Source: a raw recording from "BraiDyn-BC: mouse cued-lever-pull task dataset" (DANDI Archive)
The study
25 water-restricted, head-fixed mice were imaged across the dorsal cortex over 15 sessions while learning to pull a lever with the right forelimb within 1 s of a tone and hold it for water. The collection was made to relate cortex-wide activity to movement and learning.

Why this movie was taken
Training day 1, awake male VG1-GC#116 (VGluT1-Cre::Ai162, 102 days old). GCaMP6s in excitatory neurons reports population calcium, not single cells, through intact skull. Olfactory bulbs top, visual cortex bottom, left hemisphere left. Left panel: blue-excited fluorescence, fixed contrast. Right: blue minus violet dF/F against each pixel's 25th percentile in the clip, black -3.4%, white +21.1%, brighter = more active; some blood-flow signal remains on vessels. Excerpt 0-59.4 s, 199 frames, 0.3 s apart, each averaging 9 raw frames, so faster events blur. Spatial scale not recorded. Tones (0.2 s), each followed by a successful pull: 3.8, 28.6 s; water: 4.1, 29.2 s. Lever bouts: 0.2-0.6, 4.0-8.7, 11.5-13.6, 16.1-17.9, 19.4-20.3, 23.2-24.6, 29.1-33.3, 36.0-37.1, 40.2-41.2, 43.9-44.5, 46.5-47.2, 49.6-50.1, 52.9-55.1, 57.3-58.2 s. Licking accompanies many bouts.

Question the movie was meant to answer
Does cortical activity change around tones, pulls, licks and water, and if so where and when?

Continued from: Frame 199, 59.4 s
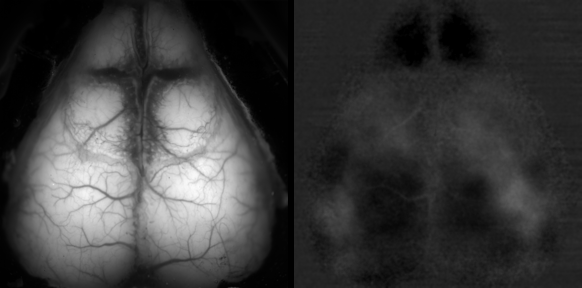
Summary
Excitatory neurons across the dorsal cortex, linked by thalamic, callosal and neuromodulatory pathways, moved through recurring and mostly bilateral states. Between bouts, lateral patches in probable barrel cortex, often with visual or medial frontal cortex, became active while central parietal fields, probably limb and trunk somatosensory cortex, sank (10.8, 15.9, 39.6, 52.5 s). During or shortly after many bouts those fields returned (12.0-13.2, 17.1, 36.6-37, 44.4, 54.0 s), probably carrying limb and postural feedback. Bouts with sustained licking, rewarded or not, added strong anterolateral frontal and orofacial activity (5.1, 12.3, 24.3, 29.4, 36.6 s). The parietal fields stayed high through the long holds, fading by 9.6 and 34.5 s. The left forelimb territory became brighter than the right near the end of most bouts (13.2, 17.1, 41.1, 44.7, 47.7, 54.6 s). Abrupt posterior surges appeared near some bout onsets (0.0, 22.8, 46.2, 49.5 s) and collapsed within about 0.6 s. Sinus flares at movement onset show that a vascular signal was mixed in.

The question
Largely yes for movement, no for tone and water. The parietal fields rise during or just after many bouts, including unrewarded ones (17.1, 44.4, 54.0 s). The left-minus-right forelimb difference grew from before the bout to its end in 11 of 13 bouts, by about 3% on average, though the right sometimes led earlier in long holds (7.5, 30.0, 53.4 s). It was smaller in the same mouse on day 7 and not clear on day 5. Anterolateral frontal and orofacial activity followed lick contacts, with nothing further explained by the lever. The second trial's response began at 28.2 s with licking, before tone and pull, so it was not evoked by either. In the first trial tone, pull, lick and water fall within about 0.3 s and cannot be separated. Similar patterns without tone or water (24.3, 54.0 s) show neither is required. Two rewarded trials cannot show learning.

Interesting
1. Visual cortex surges at or just before some pulls, with a brighter left medial strip (0.0, 22.8, 46.2, 49.5 s). The calcium-sensitive fluorescence jumps with only about 1% change in the blood-sensitive one, and brain shift is far too small, so I am fairly confident the source is neuronal. The cause is open: arousal, visual input, preparation, or the abnormal discharges known in some other GCaMP6 lines (PMC5604087). On day 5 the same mouse had similar surges, two of three with no pull in the next 2 s, which argues against a preparation-specific signal. Unbinned data, pupil video and field-potential recording would test it.

2. Probable barrel patches rise as the parietal fields sink, before many pulls. This may be a waking state, perhaps whisking or arousal, that alternates with limb-engaged activity. I am fairly sure of the recurrence, unsure of the cause. Whisker and body tracking, then regression across sessions, could identify it.

3. The olfactory bulbs swing from dark to bright over seconds, often brightening as cortex quiets (9.6, 27.0 s) but sometimes with pulls. The swing is in the calcium-sensitive signal and the blood-sensitive one hardly follows, so sniff-related firing of mitral and tufted cells is likelier than blood flow; in other mice bulb output follows sniff timing (PMC3610170). Confidence is moderate. Respiration recording and a calcium-insensitive control could test this.

4. The sagittal sinus flares near most lick onsets, even without a pull (25.8 s) or before one (28.2, 39.9 s). Both signals brighten, as when draining veins lose blood at locomotion onset in other mice (PMC11931294). Confidence is fairly high.

